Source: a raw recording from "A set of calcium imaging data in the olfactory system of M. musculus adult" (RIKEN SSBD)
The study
In vivo two-photon GCaMP imaging of sensory neurons, their axon terminals in glomeruli, and mitral/tufted cells, comparing activity during nasal airflow and during odors at several dilutions.

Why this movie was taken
It is one trial of a concentration series in a living, tracheotomized mouse; listed companion trials include a blank, other Pna dilutions and octylamine. The odor is 'Pna' (probably phenethylamine) at 1:900, read from the file label. The indicator is GCaMP3 (brighter when calcium rises), in mitral/tufted cells, inferred to be dendrites in glomeruli. Artificial sniffing, one cycle per 0.6 s (inferred). Stimulus times were not recorded; odor onset at about 55 s is only an estimate from signal timing in sampled trials of the series. Both panels show the same 509 x 24 µm strip, 0.66 µm per pixel. Top: fluorescence, fixed contrast, lightly smoothed. Bottom: dF/F against the mean of 48-53 s, 4 µm blur: black no change, red +30%, yellow +80%, white +150% or more, blue -25%, cyan -50%. 207 frames, 0.106 s apart, each the mean of 3 scans, cover 48.0-69.8 s of a 73 s recording. Motion and bleaching are not corrected; detector offset is not subtracted.

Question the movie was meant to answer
Does fluorescence in this strip change around the estimated odor time or with the sniff cycle, and if so where, when and in which direction?

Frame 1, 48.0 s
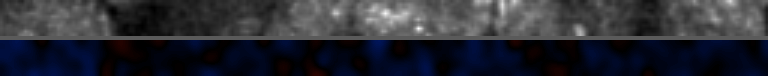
The strip crosses the glomerular layer of a living mouse's olfactory bulb, where sensory axons expressing the same odorant receptor converge on a glomerulus and release glutamate onto mitral and tufted cell dendrites. These output neurons carry GCaMP3, so brightening reports calcium entering their dendrites with synaptic drive and spikes, while periglomerular and other interneurons, unlabelled here, shape that drive through inhibition. The granular bright patches are probably dendritic tufts of several neighbouring glomeruli, and the darker gaps probably the spaces between them or vessels; a few brighter spots may be thick dendrites or tufted cell bodies.

Because the mouse is tracheotomized, artificial sniffing sets nasal airflow, which in other work can itself excite sensory neurons mechanically. The trial asks how probable phenethylamine, an amine known to activate trace-amine receptors and their dorsal glomeruli, changes activity on top of that rhythm. Glomeruli with different receptor inputs could be excited, suppressed or unaffected.

About 7 s before the estimated odor onset, the dendrites look to be at rest: most sit slightly below their 48-53 s mean, with small scattered patches slightly above and no whole glomerulus lit. This weak dip could be one phase of the sniff cycle or noise; one frame cannot tell.

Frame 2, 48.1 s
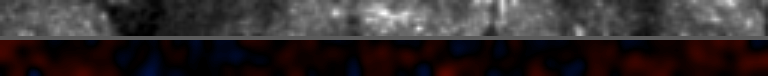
The mitral and tufted cells still show no glomerulus-specific response. Within 0.1 s, though, most of the strip goes from slightly below its 48-53 s mean to slightly above it, by well under 30%, while the dark stretch beside the first bright patch, and small spots elsewhere, stay at or below the mean. The rise spans neighbouring glomeruli that probably receive different receptor inputs, so it does not look like the selective drive an odor would give.

One possibility is a shared input: an artificial sniff could push air across many sensory neurons at once, and GCaMP3 can begin to brighten within about 0.1 s. A small pulse- or breathing-driven shift in focus, or frame-to-frame noise, would look much the same. A sniff-locked signal should return about every 0.6 s, or every five to six frames, so this single swing does not yet count as a response.

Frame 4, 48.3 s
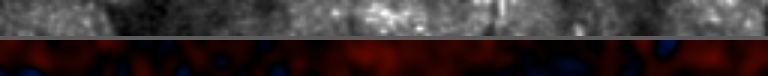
The weak, shared rise in the mitral and tufted cells strengthens to a maximum near 48.2 s, about +6-8% in the patches, and has begun to fade by 48.3 s. It is strongest in three separated dendritic patches, at the two ends and in the bright centre. The dark stretches between them stay nearer the mean, though unsubtracted detector offset would also mute changes there.

If it is real calcium, several glomeruli are being excited together, as a pulse of airflow over many sensory neurons could do; this is too early for the estimated odor onset. The patches do not fade quite alike: the first loses nearly half its rise within about 0.1 s, while the centre and the last patch keep more of theirs. GCaMP3 decays over roughly 0.2 s in beating heart cells [PMC4630588], so even the faster fall could be a calcium signal ebbing, and noise or movement could still add to it. A sniff-driven rise should peak again near 48.8 s.

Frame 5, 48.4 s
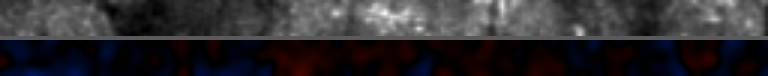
The mitral and tufted cells lose most of the weak shared rise. The first glomerular patch now lies slightly below its 48-53 s mean and the dark stretch beside it close to or just below it, the bright centre has fallen close to its mean, and the last patch is a mixture with one small raised spot. Only the dendrites on the flank of the centre nearer the first patch stay clearly raised, at a few per cent.

The centre loses most of its remaining rise in about 0.1 s, which is quick, but a calcium signal can do this: GCaMP3 decays over roughly 0.2 s in beating heart cells [PMC4630588]. The speed alone therefore does not separate calcium from movement. The rise and fall could be one sniff cycle, with drive to several glomeruli ebbing between air pulses. The slight dip need not mean inhibition, because the baseline averages over whole sniff cycles and a trough would fall below it. A return near 48.8 s remains the test.

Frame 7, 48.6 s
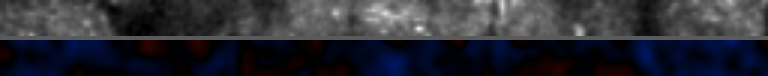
The mitral and tufted cells have swung into the low half of the weak fluctuation. By 48.5 s the first patch, the bright centre and the last patch all sit slightly below their 48-53 s mean, by well under 25%, and most remain there at 48.6 s with a hint of recovery. The flank of the centre that had stayed raised is now close to the mean.

The three patches that rose most near 48.2 s are among those that dip now, about 0.3 s later, and the earlier low frame at 48.0 s lies 0.5-0.6 s back. That spacing fits one 0.6 s artificial sniff, with receptor input probably ebbing across several glomeruli together, and no active inhibition is needed to explain it. Tissue motion locked to the airflow could keep the same rhythm, however. The small raised spots in the dark stretch change place between frames, as noise would. One cycle is not proof; the expected peak near 48.8 s is still to come.

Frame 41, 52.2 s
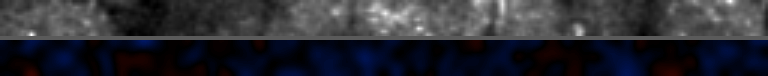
The mitral and tufted cells keep their resting state, and the weak shared fluctuation has returned with every sniff, with no odor-like, glomerulus-specific response. The predicted peak came at 48.8-48.9 s, about +6-8% in the first patch, centre and last patch, and peaks then followed about every 0.6 s. The latest runs from a low at 51.6 s to a high at 51.8 s and a low at 52.1 s, six sniffs after those near 48.2 and 48.5 s. Random noise is now a poor explanation.

The dim stretch next to the first patch shares the rhythm at only about 2% either way. The centre follows the first patch by about 0.03 s on average, so the first patch's earlier fade at 48.3 s was probably a small phase difference. In other work, air pressure itself excites sensory neurons and drives a respiration-locked rhythm in the bulb [PMC8007577], so airflow-evoked drive is plausible. The tissue does not shift measurably within the image plane at the sniff rhythm, which argues against sideways movement, but a pulsing change in focus remains possible.

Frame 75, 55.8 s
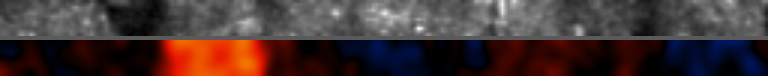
Mitral and tufted cell dendrites in one glomerulus have begun a strong, selective response. The responding zone, about 65 µm wide and sharply bordered, fits a single mouse glomerulus, so part of the dim stretch I suggested was a gap or vessel is a glomerulus with low resting fluorescence; the darkest part beside the first patch rises by only a few per cent.

Averaged across the zone, GCaMP3 is weakly raised at 55.2 s, reaches about +30% by 55.4 s, dips to about +19% at 55.6 s, then climbs to about +40% at 55.8 s and is still rising. The second rise follows the first by about one sniff and is already larger, as if each air pulse delivers more drive before calcium has cleared. The first patch, centre and last patch only keep their weak rhythm, so shared movement cannot explain this.

Dendrites just beyond the centre also change: they step up to about +8-10% at 55.5-55.6 s and stay near +7%, well outside their earlier 1-2% fluctuations. This is a weak second response, probably a less sensitive input or spread of excitation between glomeruli.

Probably receptors feeding the strong glomerulus detect the amine. The onset estimate itself came from such signals, but in the blank trial of this series the same dendrites rise by no more than about 6%.

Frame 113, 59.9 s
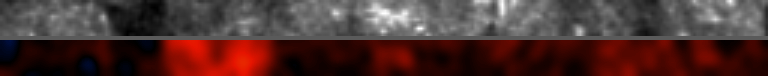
The responding glomerulus has been driven through seven sniffs since 55.8 s, and its mitral and tufted dendrites pulse with each one on top of a sustained calcium rise. Averaged across it, the peaks grow from about +50% near 55.9 s to +53-55% for the four sniffs between 56.6 and 58.4 s, then shrink to about +48% at 59.0 s and +45% at 59.5 s, with the last trough near +24% at 59.9 s. This modest decline could be sensory adaptation, rising inhibition or falling odor; calcium and GCaMP3 do not clear between air pulses, so the troughs stay high.

The strong response keeps its sharp borders, which fits input confined to one receptor's glomerulus, but the surroundings are not silent. The last patch and the dendrites between it and the centre now pulse from a raised level, up to about +20% at 56.7 s; the first patch peaks near +15%, and the dendrites just beyond the centre stay near +7-8%. The first patch strengthens somewhat in the blank trial too, but the last patch falls slightly there, so its rise is probably weak odor drive. The strong glomerulus leads: it is already rising at 59.4 s while the centre is at baseline, and the centre and last patch peak near +15-17% at 59.6-59.7 s. This lag argues against one shared movement.

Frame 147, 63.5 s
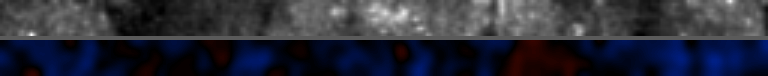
The odor drive has ended, and one set of output neurons has answered its end with a burst. Mitral and tufted dendrites of the responding glomerulus give a last strong pulse near 60.7 s (about +40%) and a weaker one at 61.3 s (about +24%), then reach baseline by about 61.9 s. As that pulse weakens, the last patch and the neighbouring dendrites on its near side jump from about +7% at 61.1 s to about +40% in the patch and +28% beside it at 61.4-61.6 s, well above any of their pulses during the odor. A second pulse of about +26% follows one sniff later, near 62.0 s, and it is over by 62.4 s.

This burst begins as the drive falls, so it is probably an odor-off response: either rebound or release from inhibition that held this patch down, or better excitation by the falling concentration. In other work, stronger odor recruits more suppression of mitral and tufted glomeruli [PMC11908152]. The burst recurs at the same time at the other two dilutions, is smaller with octylamine and is absent from the blank, so movement or chance cannot explain it.

The weak airflow rhythm then continues in the first patch, low at 62.9 s, highest at 63.2 s and low again by 63.5 s. The side of the responding glomerulus toward the bright centre settles a few per cent below baseline, which could be inhibition or calcium depletion after the odor. Dendrites beyond the centre have nearly returned to baseline.

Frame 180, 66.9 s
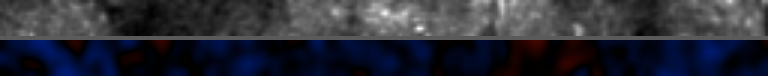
The output neurons have stayed at rest, with no second odor response. GCaMP3 in the mitral and tufted dendrites of the responding glomerulus remains about 2% below baseline on average, and about 4% below on the side toward the bright centre. The same side dips after this odor at the other dilutions but not in the blank trial, so a small after-effect such as inhibition is more likely than bleaching.

The weak airflow rhythm keeps its pre-odor timing: the first patch is lowest at 66.4-66.5 s, climbs close to its 48-53 s mean by 66.8 s and dips again by 66.9 s, 31 sniffs after the 48.2 s peak. Its peaks sank from about +4% at 63.2 s to about -4% at 66.2 s, and the latest is already higher. Reduced drive, lingering inhibition or a slight focus change could lower them.

The last patch also sits about 5% low, but it does so in the blank trial too, so this need not follow from the odor. Dendrites beyond the centre are close to baseline. A strip between them and the last patch brightens by several per cent for one sniff near 66.2 s and fades again, perhaps a brief spontaneous burst.

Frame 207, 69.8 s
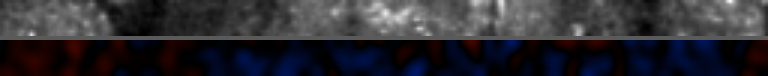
The output neurons end this stretch at rest, still carrying the weak airflow rhythm. GCaMP3 in the first patch falls below its 48-53 s mean by 69.4-69.6 s, recovers near 69.7 s and exceeds the mean at 69.8 s, 36 sniffs after the 48.2 s peak. Its peaks have crept back up since 66.2 s, so their fall was not a steady loss from bleaching or lasting inhibition. The centre again lags slightly, deepest at 69.5-69.6 s and only partly recovered at 69.8 s, as if airflow drives glomeruli at slightly different phases.

Dendrites beyond the centre sit within about 1% of baseline and follow the first patch's rhythm by about 0.2 s, very weakly, as they did before the odor. The tissue does not shift measurably sideways with the sniffs, so a late-phase input is at least as likely as displacement.

The responding glomerulus stays slightly below baseline, most on the side toward the centre. Across the movie, one glomerulus showed a strong, reversible, probably odor-driven rise, dendrites beyond the centre responded weakly, and the last patch burst as the odor response ended. The shared rhythm beneath them is probably airflow-driven calcium, with some contribution from focus change still possible.

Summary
Sensory neurons with the same receptor drive mitral and tufted cell dendrites within a glomerulus, where GCaMP3 reports the resulting calcium. From 48.0 to about 55 s, these output neurons carried only a weak fluctuation, about 5-6% either way in the bright patches and 2% in the glomerulus that later responded, repeating with the 0.6 s sniff. At 55.2-55.3 s that glomerulus, about 65 µm wide, began a selective response of 11 sniff-spaced pulses. Averaged across it, they grew from about +30% to +53-55% between 56.6 and 58.4 s, then declined to +40% at 60.7 s and +24% at 61.3 s, reaching baseline by about 61.9 s. Probably each air pulse renewed receptor drive until the odor was removed. Neighbours were not silent: dendrites beyond the centre stayed near +7-8%, and the last patch pulsed up to about +20%. As the strong response faded, the last patch and the dendrites beside it burst to about +40% at 61.4 s and +26% at 62.0 s. No further odor-like response followed by 69.8 s.

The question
Yes to both. Fluorescence increases strongly in one glomerulus from about 55.2 to 61.7 s, pulsing with the sniffs, and weakly beyond the centre; the last patch rises moderately from about 56 s and most strongly at 61.3-62.2 s, as the response ends. In the blank trial the strong glomerulus rises by at most about 6%, and the last patch shows no burst. The strong rise, the weak rise beyond the centre and the burst all recur at the other two dilutions, so the odor is the likely cause, although its exact times were not recorded. Elsewhere the sniff cycle moves fluorescence a few per cent up and down, with or without odor. Sideways tissue movement at the sniff rhythm is negligible. In the octylamine trial, the rhythm nearly vanishes in the first patch for about 3 s after that odor while the last patch keeps it. This favours calcium over movement of the whole tissue, though a small focus change cannot be excluded.

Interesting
The last patch is most active when the odor response ends. It may be released from inhibition, rebound, or prefer a falling concentration; stronger odor is known to recruit more suppression of some mitral and tufted glomeruli [PMC11908152]. Confidence is high that the burst is real, because it repeats at the other dilutions, and low about its cause. Recording odor concentration, with sensory terminals imaged in the same patch, would separate these.

Pulse size in the strong glomerulus builds over the first three sniffs, holds for about four, then declines. This probably combines odor build-up and GCaMP3 summation with later receptor adaptation or inhibition. The time course is clear, the cause is not. Simultaneous imaging of sensory terminals would help.

The side of that glomerulus toward the centre responds most and afterwards sits about 4% below baseline, as at the other dilutions but not in the blank. Its dendrites may be driven more and then inhibited or left with less calcium. I am moderately sure of the pattern, less of its meaning, because the baseline offset affects dF/F. Imaging sparsely labelled mitral and tufted cells would test it.

